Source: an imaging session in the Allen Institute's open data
# A motor cortex that begins to discharge as the mouse loses interest

For three quarters of an hour, a patch of mouse motor cortex went through an orderly routine. A few cells answered the start of each trial, others ramped up as a water spout approached, and one burst just before the mouse drank. Then the same patch started doing something quite different, and the mouse began to let the water go by. Every so often, the whole field lit up within about 35 milliseconds and went dark again.

These discharges look like the brief spikes seen between seizures in epileptic cortex. They tended to arise when three cells had fallen quiet, and they were often followed by licking. Meanwhile, the neuron that the experiment was meant to train did not become more active. All of this comes from one session in one mouse.

## The circuit and the task

The cells lay 150 micrometres deep in primary motor cortex, in upper layer 2/3. This layer combines sensory and frontal input and passes it to the deeper neurons that command movement. Its excitatory cells excite one another and are held in check by local inhibitory cells.

A two-photon microscope followed calcium fluorescence, an indirect sign of firing, in 36 hand-picked cells at 58 frames per second for 58 minutes. Each signal also includes the neuropil, the mesh of axons and dendrites around the cell. Activity is given here as a percentage above each cell's slowly changing resting glow. The mouse was a thirsty 14-week-old male carrying the gene-editing enzyme Cas9. The records do not name the calcium indicator, the labelled cell type, any edited gene or the day of training.

One neuron, the conditioned cell, controlled the spout. After a tone, its brightness set the speed at which the spout travelled 7 millimetres toward the mouth. The spout had ten seconds to arrive, and the mouse then had two seconds to lick for water, or the spout counted as ignored. The spout arrived on 331 of 333 completed trials, typically in 5.8 seconds, and the mouse collected 309 rewards.

## The whole field discharges at once

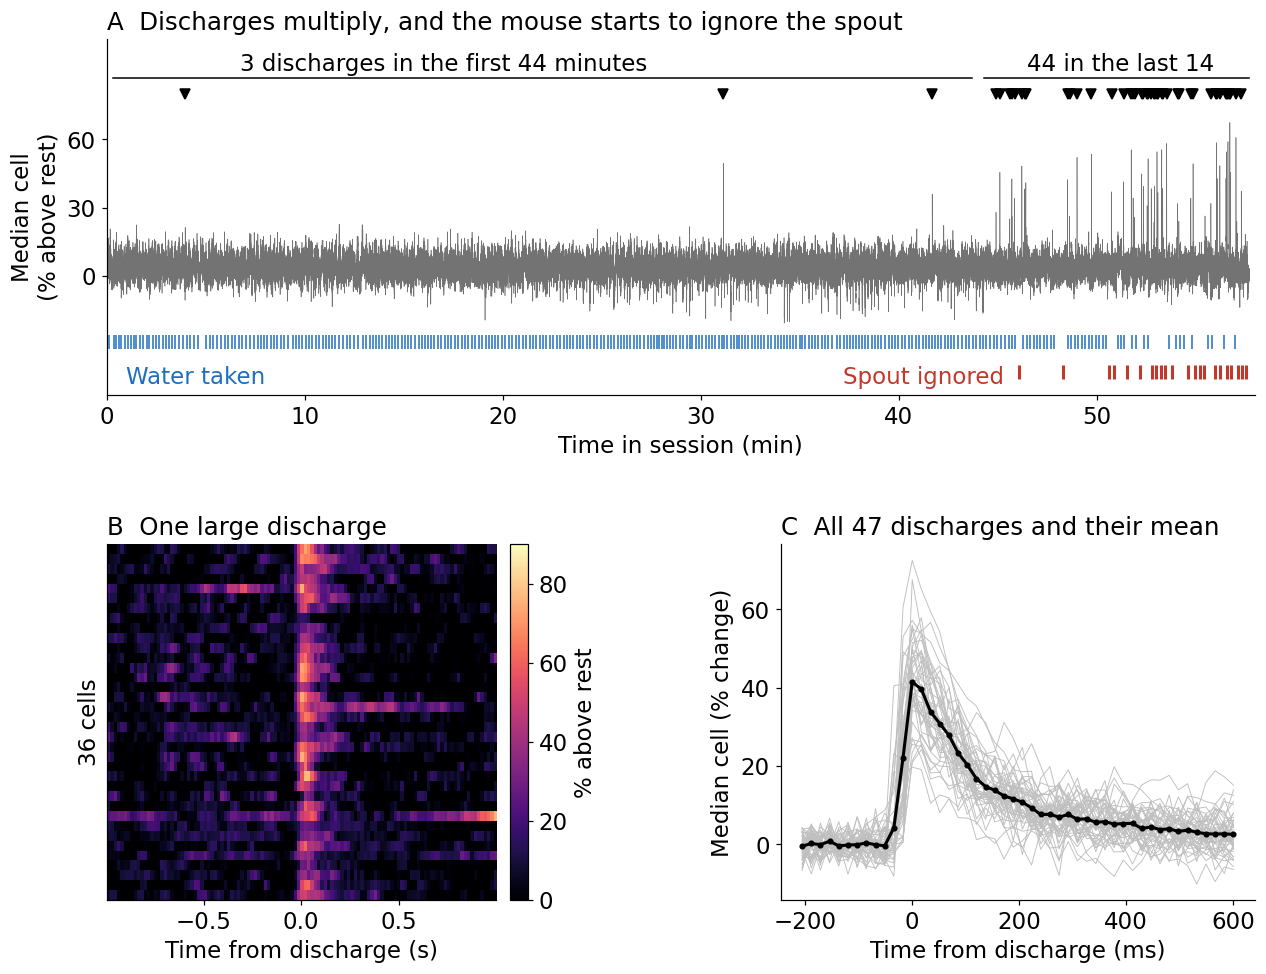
Ordinary activity was sparse. In the first 26 minutes, the median cell made a large, abrupt rise (above roughly 30%) only 1.2 times a minute. Sixteen cells did so less than once a minute, and the conditioned cell about eight times.

Against this background, 47 discharges stood out, each a sudden jump of more than 20% in the median cell. The average jump was 40%. It was complete in two frames and decayed with a time constant of about 125 milliseconds. In a typical discharge, 32 of the 36 cells rose beyond their usual fluctuations. Discharges came singly, never less than 1.6 seconds apart, and none grew into a prolonged, seizure-like episode.

Brain movement is a poor explanation. Movement in this field brightened some cells and dimmed others, whereas the average discharge brightened all 36, by 16% to 57%. Stray light is unlikely too, because the events had the fast rise and slower tail of a calcium signal and tended to add more light in brighter cells. The tone did not trigger them: only one fell within 0.3 seconds after it, as chance predicts.

Their evenness does suggest that much of the light came from neuropil. A discharge is therefore best read as a massive volley of activity in and around these cells. It does not prove that every cell body fired.

Other work offers a close parallel. Steinmetz and colleagues (eNeuro, 2017) described large, brief, stereotyped events in some mouse lines that express calcium indicators, most prominent over motor, somatosensory and frontal cortex. Electrical recordings showed that they resembled interictal spikes, the discharges that occur between seizures. The likely mechanism here is the same kind of event, in which mutual excitation briefly outruns inhibition. Without an electrical recording, that remains an interpretation. The published events were also more frequent, at roughly 6 to 30 a minute, and came from different mouse lines.

## Discharges tend to arise from a lull

Only three discharges occurred in the first 44 minutes, when the mouse collected water on all 260 arrivals of the spout. The remaining 44 came in the last 14 minutes, about three a minute. Over that stretch the mouse ignored 22 of 71 arrivals. Its drinking had been waning for some time, from a median of 13 licks per reward early on to five at the end. Yet the discharges multiplied before refusals became common: twelve came while it was still taking 33 of 35 rewards. They could be a cause of its withdrawal as well as a result.

No discharge occurred within 1.5 seconds after a lick. At random nearby times, about eight would have fallen within the first second alone.

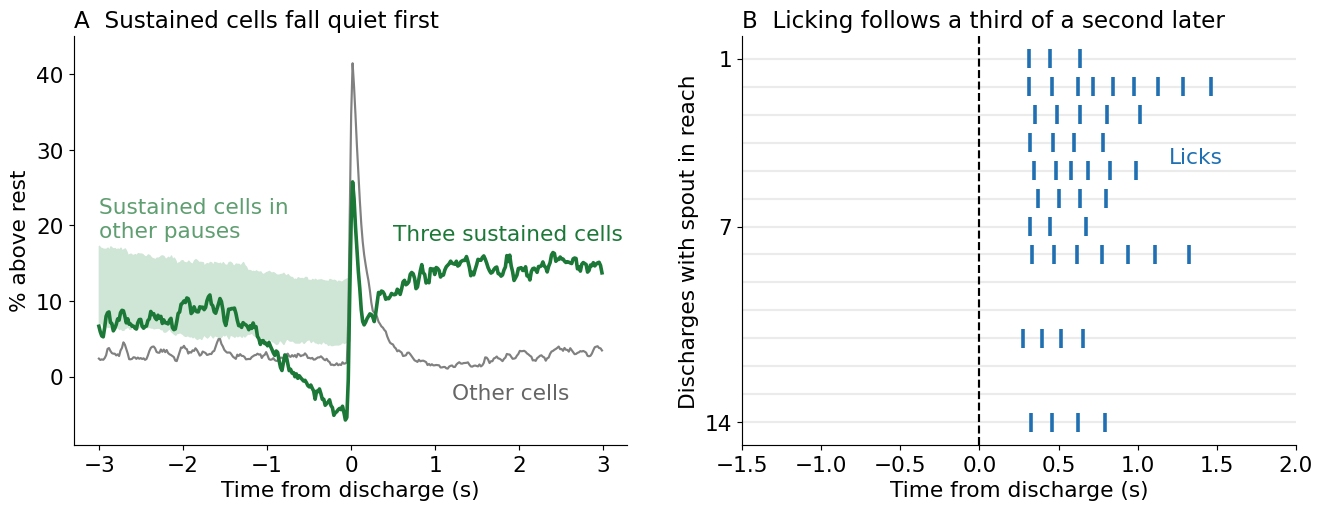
Three cells marked the vulnerable moments more closely. Call them the sustained cells, because their activity came in broad swells lasting seconds. They were active when the mouse engaged with the spout: just after late arrivals they stood 17% to 41% above rest if it drank, and only 6% to 13% if it did not.

On average, these cells began to fade about a second before a discharge. In the last half second they averaged 3% below rest, against 9% above rest in other pauses in licking. They were lower than at the same stage of neighbouring trials before 38 of the 43 discharges with a stable image. In each half of the events they were among the four cells that fell most, the fourth being very sensitive to brain movement. Most of the field barely changed. A sideways slip of the image cannot explain the fade, since it would push one of the three in the opposite direction from the other two.

Cortical state is known to shift from second to second with the activity of noradrenaline and acetylcholine fibres (Reimer and colleagues, Nature Communications, 2016). In people with epilepsy, interictal discharges grow more frequent as sleep deepens (Whitmarsh and colleagues, Brain Communications, 2026). A reasonable guess is that the sustained cells report arousal, and that a sated, drowsy mouse slips into moments when its cortex synchronises easily. If they are inhibitory cells, their silence could itself release the brake, but their identity is unknown.

Two results limit this account. First, a lull was not enough. Late in the session, deep lulls raised the discharge rate about fivefold, but only 22 of 110 contained one. Earlier, the sustained cells spent nearly six minutes equally far below their resting glow, and discharges were almost absent. Something slower must also have changed. Satiety and fatigue cannot be separated from prolonged laser exposure, or from a drift of the tissue during the last 20 minutes. Second, discharges did not predict individual lapses in this small sample. They occurred at 3.6 a minute during late approaches that the mouse ignored, and 3.8 a minute during those that ended in drinking.

## A discharge is often followed by licking

Fourteen discharges happened with the spout within half a millimetre of its final position, where the tongue could readily be detected. Ten of them were followed by licking within half a second. Comparable pauses with the spout in reach ended that quickly only about one time in ten.

The delay was remarkably fixed. All ten first licks landed between 0.27 and 0.37 seconds after the discharge. Each began a bout of three to nine licks at the normal rhythm of about seven a second, and eight of the ten bouts earned no water. Across discharges, the sustained cells also recovered, reaching 14% above rest one to two seconds later, against 8% after equally deep lulls with no discharge.

The discharge thus often marks a switch from quiet to action. A single twitch would not produce a rhythmic bout. More probably the volley either rouses the animal or sets off the brainstem circuit that generates licking. An unrecorded event that both startles the mouse and excites its cortex would give the same order, and the sample is small.

## The conditioned cell did not become more active

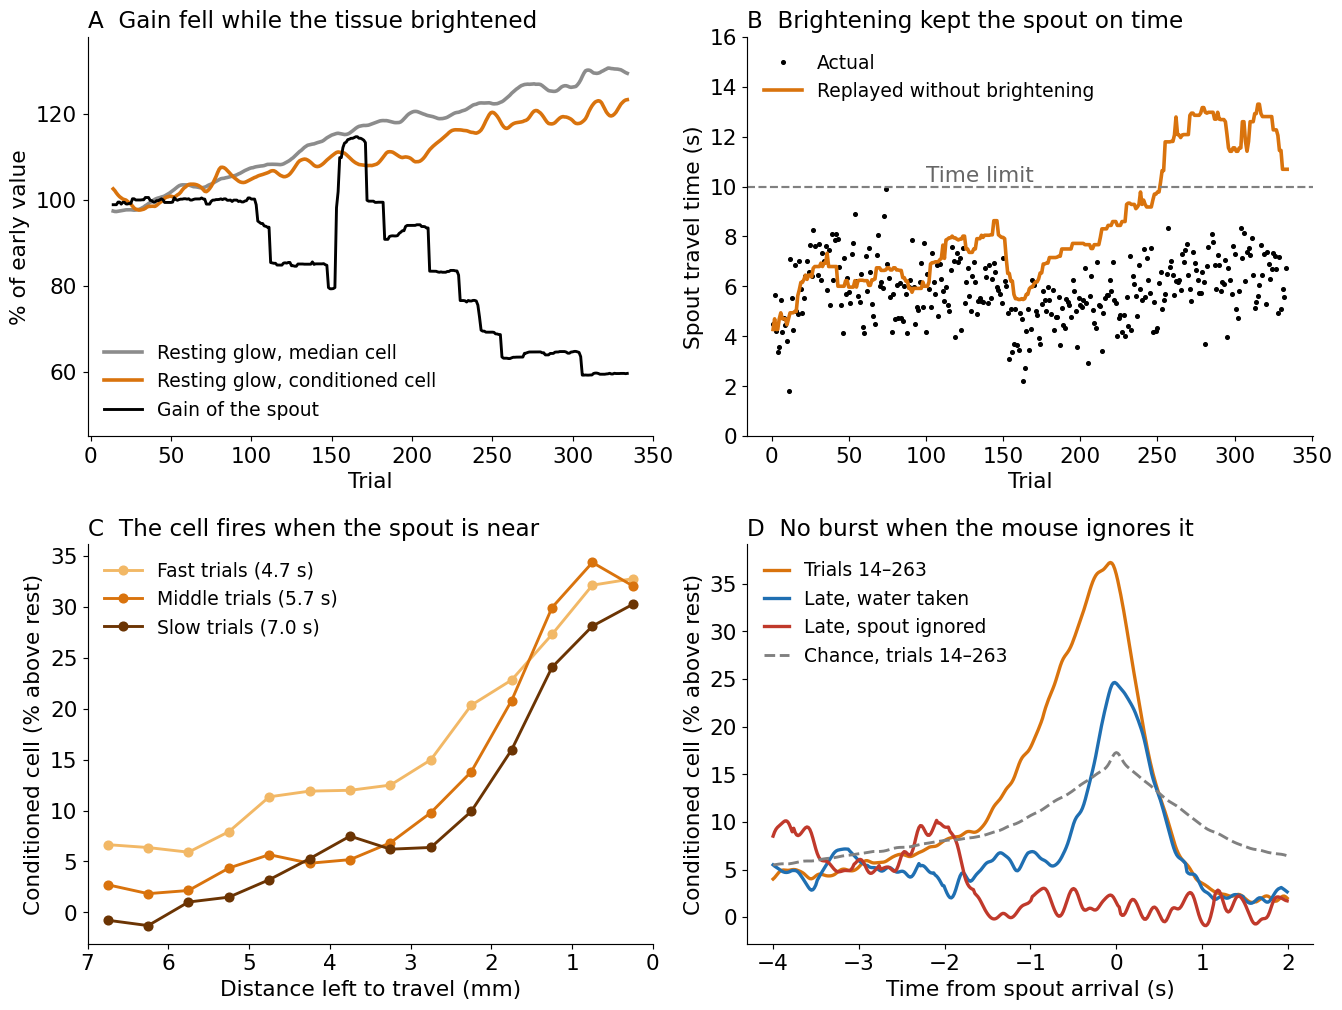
Mice can learn to raise the activity of a single rewarded motor cortex neuron within 15 minutes (Hira and colleagues, Nature Communications, 2014). At first sight this mouse did so too. Between an early block of 50 trials and the last 70, the gain linking fluorescence to spout speed was turned down by 38%, with one temporary increase along the way. Yet travel time hardly changed, from 6.5 to 6.7 seconds.

The cell's activity tells otherwise. During the approach it averaged 11.5% above rest in the early block, 8.9% in the last 50 trials before the mouse lost interest, and 5.3% in the final 70.

What rose was its resting glow, by 20%. That was not special to this cell: 33 of the 36 brightened, the median by 28%. Because the level at which the spout began to move lay below the resting glow, the spout crept forward even when the cell was quiet. Resting glow supplied 45% of the drive early and 77% late. Throughout the second half of the session it would have delivered the spout in time on every trial by itself. With the brightening taken away, the cell's recorded activity would have succeeded on only 16% of the last 70 trials, where 69 actually succeeded.

The brightening could be optical drift or a slow, general rise in calcium. Either way, the mouse had little to gain by changing this neuron, since water came almost regardless. That weak link between activity and outcome may be why no learning appeared. It says nothing about what the mouse may have learned on earlier days.

## The conditioned cell bursts when the mouse is about to drink

The cell was nonetheless sharply tied to the task. Over the 250 main trials before interest waned, it averaged 4% above rest during the first half of the spout's journey and 31% in the last millimetre. It climbed over the same final two to three millimetres on fast and slow trials alike.

Some peak at arrival is inevitable, because a burst pushes the spout home. Unrelated stretches of the cell's own activity, played through the same rule, averaged 15% (range of chance, 13% to 17%) over the last half second. The real value was 35%. The burst came too late to help much, however. Its timing saved only about a quarter of a second per trial over those unrelated stretches.

The late trials separate the spout's approach from the mouse's response to it. When the mouse went on to drink, the cell averaged 17% over that last half second. When the spout made the same journey and was ignored, it averaged 2%. Licking alone was a weaker partner: the few bouts at other times came with about 10%, against 34% for the main bouts at arrival.

The cell probably takes part in meeting the spout, perhaps through a movement of the face, body or tongue. Licking began before arrival on 99% of the main trials, and earlier licks that fell short would have gone undetected. Influence would then run both ways around the loop. The cell moves the spout, and the nearing spout, if the mouse cares about it, recruits the cell.

## A few neighbours divide up the trial

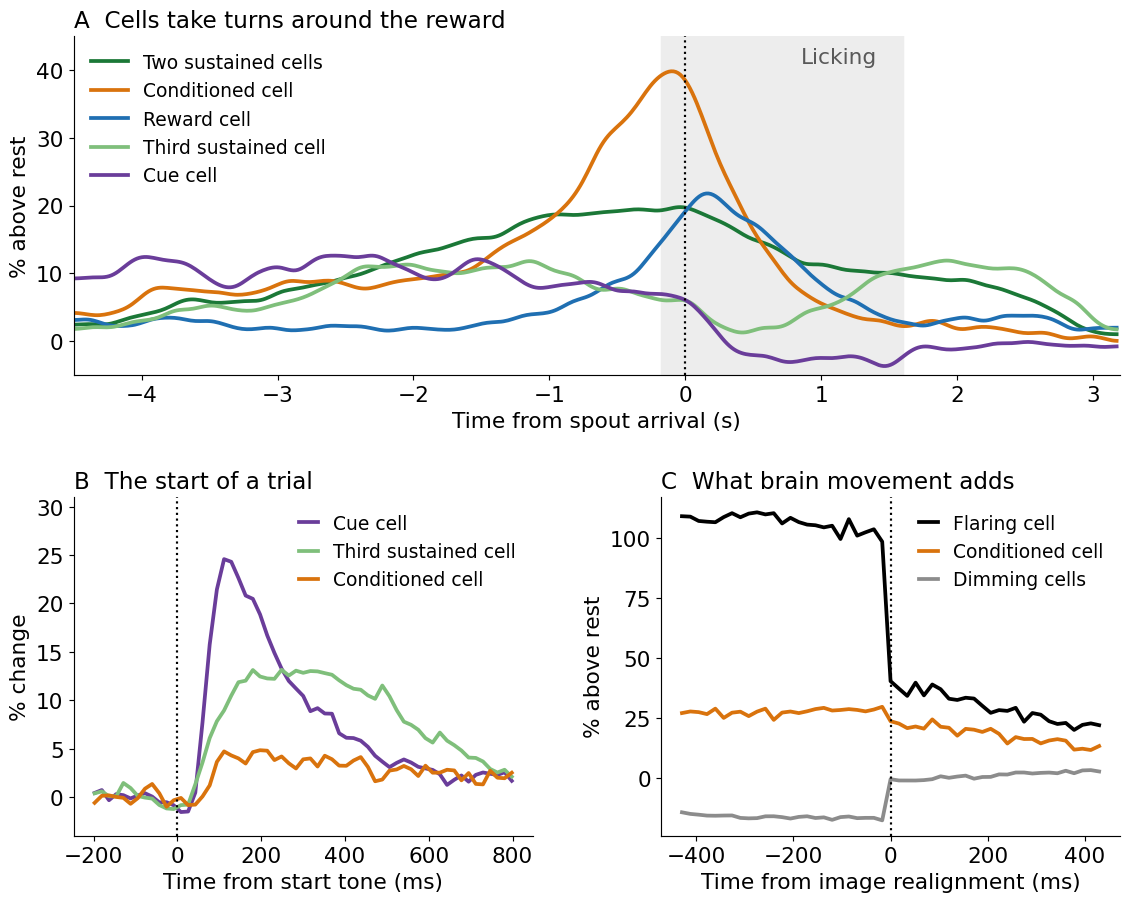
Four cells responded strongly to the start of a trial, reaching half their peak within about 60 to 95 milliseconds of the tone. The spout's motor started almost simultaneously, so either could be the trigger. The sharpest, a cue cell, peaked at 25% after 110 milliseconds and rose on 92% of trials. It stayed mildly active while the spout travelled and shut off during drinking. The conditioned cell managed only about 4% at the tone. The withdrawal of the spout between trials weakly excited a mostly different set of five cells, with only the cue cell in both groups.

These fast responses outlasted the mouse's interest. On ignored trials the cue cell still responded, at about 60% of its usual size. Two sustained cells responded more than usual, 16% against 9%. News of the trial's start still reached motor cortex, and what failed was the later step toward drinking.

Around the reward, cells took turns, shown here as the average of 80 early trials. Two sustained cells were halfway up their ramps 2.7 and 2.3 seconds before arrival. The conditioned cell reached halfway 0.8 seconds before arrival and peaked 0.1 seconds before it, close to the first lick. A reward cell, already rising as licking began, peaked 0.2 seconds after arrival. The third sustained cell swelled during the approach, dipped during drinking and peaked again at 1.9 seconds. Single trials were looser, with the conditioned cell peaking before the reward cell about four times in five. The order probably reflects inputs tied to successive stages of expecting, reaching for and swallowing water, and need not mean that these cells drive one another.

The last two cells changed in opposite directions over the hour. The reward cell's average during drinking shrank from 14% to 5%. The third sustained cell's activity after reward grew steadily from 7% to 38%, and its response to the start of a trial also roughly tripled. Hira and colleagues found that cells active just before reward strengthen and those active after it weaken, yet here the later cell was the one that grew. Growing satiety could be behind both changes, though a slow shift of focus cannot be excluded.

## An apparent wave of inhibition is mostly movement

One striking pattern is largely false. As the session went on, one cell flared to twice its resting brightness just before each reward while about a dozen others dimmed. It looked like a cell learning to suppress its neighbours.

The microscope, however, realigned its measuring regions to the tissue about once a second. When a realignment caught one of these episodes, the pattern collapsed in a single frame, too fast for calcium. The flaring cell dropped from 101% to 37%, and the dimmed cells recovered from 17% below rest to 1% below. Each cell's sensitivity to image shifts predicted its part in the pattern, with a correlation of about 0.9. The brain was being displaced as the mouse got ready to lick, and the displacement grew about fourfold before the mouse lost interest. Some of the flaring cell's activity survived realignment and may be real.

The conditioned cell changed much less at those moments, from 28% to 22%, so movement may supply about a fifth of its burst. The burst also stayed nearly constant while the displacement grew, so most of it is probably real firing. The clearest change in the mouse over those trials may have been in how it moved.

## What the session adds up to

In the engaged mouse, these layer 2/3 cells were mostly quiet, with a handful marking the start of the trial, the approach and the reward. As engagement faded, the fast responses remained, while the burst before drinking halved and dropped out altogether when the spout was ignored. In the lulls, the circuit became prone to discharging all at once. Whether that tendency belongs to this animal's preparation or to drowsy motor cortex more widely is open, and an electrical recording alongside a measure of the pupil would be the direct test.

